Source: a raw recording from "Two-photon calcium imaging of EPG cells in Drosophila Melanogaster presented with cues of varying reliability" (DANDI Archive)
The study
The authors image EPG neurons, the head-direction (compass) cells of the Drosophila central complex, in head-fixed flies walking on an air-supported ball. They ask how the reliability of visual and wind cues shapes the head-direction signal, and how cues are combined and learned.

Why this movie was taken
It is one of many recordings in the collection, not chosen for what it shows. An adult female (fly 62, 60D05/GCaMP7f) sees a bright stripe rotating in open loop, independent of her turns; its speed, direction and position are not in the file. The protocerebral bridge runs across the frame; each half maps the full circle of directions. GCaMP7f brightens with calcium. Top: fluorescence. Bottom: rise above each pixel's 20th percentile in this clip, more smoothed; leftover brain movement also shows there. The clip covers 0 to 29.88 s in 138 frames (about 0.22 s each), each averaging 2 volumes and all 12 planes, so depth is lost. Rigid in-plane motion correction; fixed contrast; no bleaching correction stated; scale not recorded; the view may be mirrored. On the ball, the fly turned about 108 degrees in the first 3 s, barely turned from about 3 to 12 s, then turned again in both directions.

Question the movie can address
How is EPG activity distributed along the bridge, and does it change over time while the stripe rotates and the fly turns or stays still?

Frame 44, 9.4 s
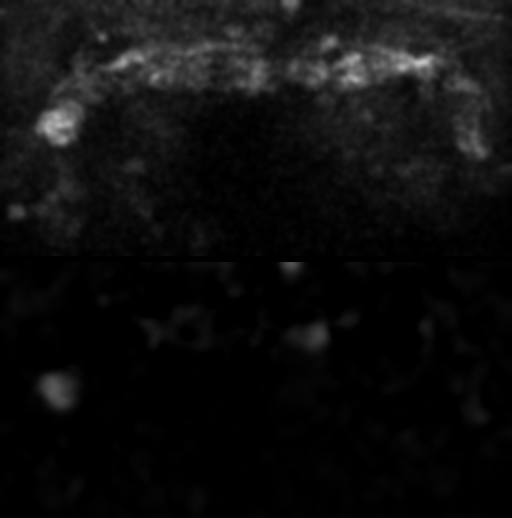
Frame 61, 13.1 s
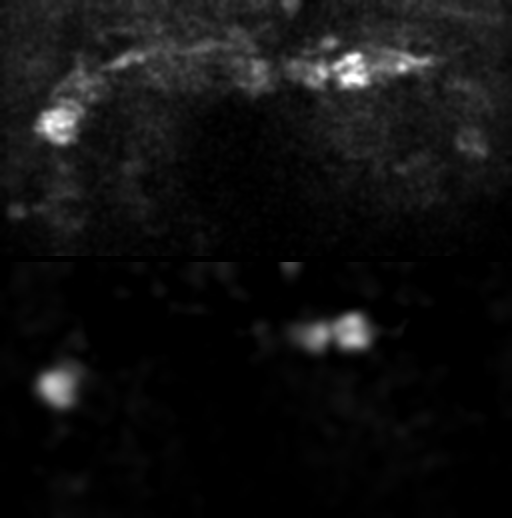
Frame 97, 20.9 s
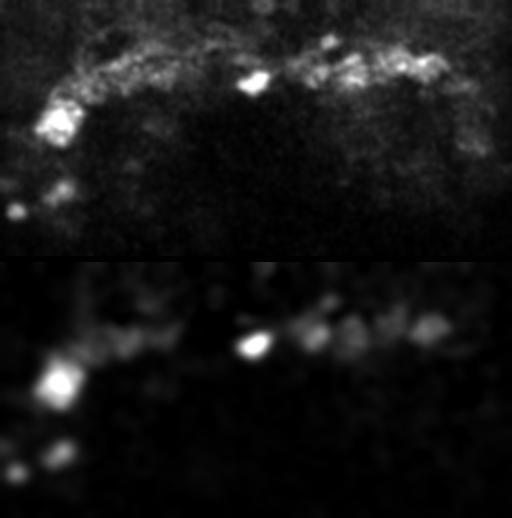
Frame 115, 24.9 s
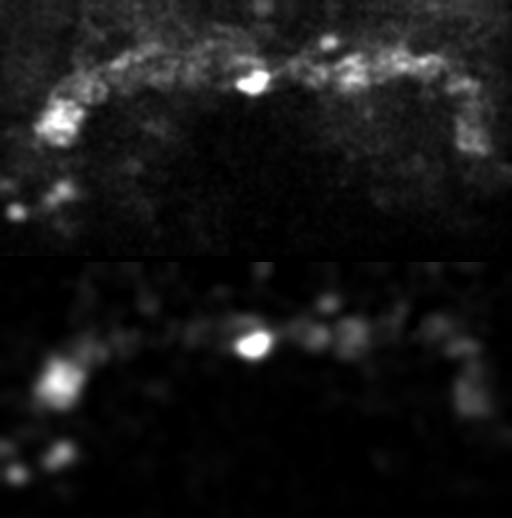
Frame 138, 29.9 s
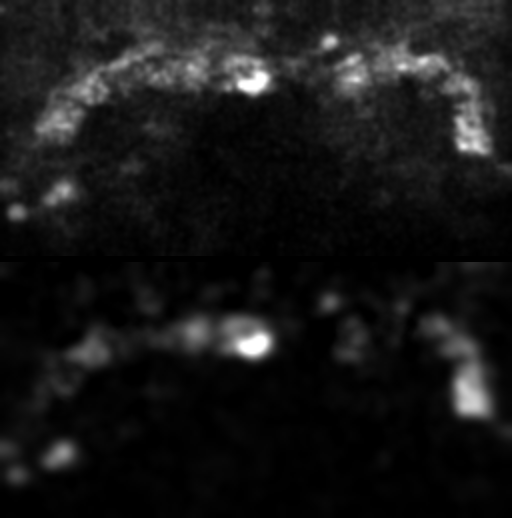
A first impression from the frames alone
A second favoured compass position appears late and coexists with the first. Seen: the near-midline and opposite-arm set is weak or absent from about 10 to 21 s (apart from the seam activity at 16.1 s), then is prominent at 22.0 to 22.9 s, remains partly active at 24.9 s, shares activity with the original bump at 25.5 s and dominates at 29.9 s. At 22.0 and 25.5 s both sets are clearly lit, so GCaMP decay alone is a less comfortable explanation at 25.5 s, where the second set has regained strength instead of only fading. Established models of ring attractors allow one bump at steady state. Inference: visual synapses may be acquiring a second offset after the conflicting fast turn from 22 s, or inhibition is too weak to eliminate one peak. Slow depth movement is a rival, since the soma near the midline also returned, but that return began earlier, near 15.5 s.

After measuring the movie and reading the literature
A compass bump changes its route in later sweeps
In the last three of eight repeated sweeps of a fly's compass activity, the bright patch stepped almost to the opposite direction, and for about a second in one sweep we cannot tell whether one patch or two were active.

Tests that cannot be run here come first: there is no stripe angle, no unaveraged volumes and no later blocks. Locking to the stripe, learning and true simultaneity are therefore untested. One test I could run went against my first reading: a single bump with indicator decay yields 2-5 two-peak frames, and the movie has 15.

The ring of compass neurons is unrolled once in each half of the bridge, so one heading lights one patch per half. The question is whether a second heading appears late and coexists with the first. Its light is real: medial left glomeruli and the right arm (B) brighten together at 21.4-23.3, 25-26.2 and 29.2-29.9 s, with the soma masked. The somata and B dissociate at 6-8 s.

Activity is organised in sweeps that return to one place about every 3.7 s, including while the fly's heading is flat. Cutting there gives eight sweeps, the last incomplete. B leads in 0 of the first 5 and 3 of the last 3, so the first reader was right that B becomes prominent late. I made this cut after seeing the data. Earlier, activity at 6-8 s was centred beside B. The bump does not circle evenly: in both complete late sweeps it goes from A to B and then back to D before the return.

Is it one bump or two? At 21.4-22.5 and 29-29.9 s, one bump with decay predicts the other half of the bridge about as well as two, and the overlap after deconvolution lasts about two frames. These two of three events are adequately explained by a handover. At 25-26.2 s two bumps predict better at every decay constant tried (0.61 against 0.52 at 0.5 s). Yet the profile there is shallow and broad, and A, B, C and B lead in turn, so rapid alternation averaged over 0.22 s frames could make it. Averaging two volumes and twelve planes can merge successive positions, the 30 s excerpt hides what follows, and imperfect alignment of the halves may broaden or add peaks.

None of the four other movies shows a clear late second position. Brief two-peak frames occur in 3 of 4 raw, fewer than here.

I favour one bump that changes its route, at about 55%, with true coexistence at about 20%. Acquisition of a second visual offset is not shown; B rises before the turn offered as its cause. The nearest paper opened, PMC12321575, fits a single bump per time point and covers rotating stripes in a figure I could not see. What may remain is the repeated near-antipodal step, seen in one fly.

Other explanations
(a) One bump alternating between places faster than the 0.22 s frames: about 20%. For: A, B, C, B lead in turn at 25.3-26.0 s. Cannot be separated here. (b) Two truly simultaneous bumps or a competing second anchor: about 20%. For: held-out two-bump advantage at 25-26.2 s and the excess over the null; residual drive at both A and B, 0.4-0.8. Against: one window of about 1.1 s, shallow trough, and one bump suffices at the other two events. A learned second offset in particular has no direct evidence; B rose at 21.4 s, before the turn from 22 s offered as cause, and B-like peaks at 13.5 and 17.9 s were already weakly present with deconvolution. (c) Depth movement, soma bleed, or imperfect alignment of the two halves making extra peaks: about 5%. The soma was masked and both halves agree, but the alignment is approximate. General gain rising with walking may add to B's strength; its size was not tested.

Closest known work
PMC12321575 (opened, parts): nearest. Same data and protocol; bump follows a cue, and cues are remapped over minutes. Left over: near-antipodal A to B steps in 3 of 3 late sweeps of one movie, and an unresolved double profile at 25-26.2 s. PMC5440168 (opened, passages): one bump per bridge half represents one heading, its model enforces a unique bump, and cue jumps are said to reset position; no continuously rotating stripe in the passages read. PMC9584540 (abstract only): theory of multiple-bump networks. PMC8115876, PMC7753972, PMC4704792 and PMC6320684 could not be opened, so prior reports of jumps or competing bumps there were not checked.

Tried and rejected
First claim of smooth circulation through B in normal order: withdrawn; no complete sweep showed A-D-B-C. Simulation R2 of 0.92 overall was fitted to its own test data, so replaced by held-out halves, where two bumps lead overall by a little (0.688 against 0.673 at tau 0.5). Constant-speed phase fit was weak (0.42-0.43). The per-frame one/two-bump test favours two bumps also in clean-sweep movies, so it is permissive. The null allows one bump per frame, with shuffled left/right residuals; it has no within-frame jumps and a smooth bump shape, so its excess does not by itself prove two bumps. Held-out halves share fibres from the same ring and an approximate alignment (best shift about 40 deg, about 22 expected), so they are not fully independent. Raw stripe trace, single volumes, single planes and later blocks were unavailable.

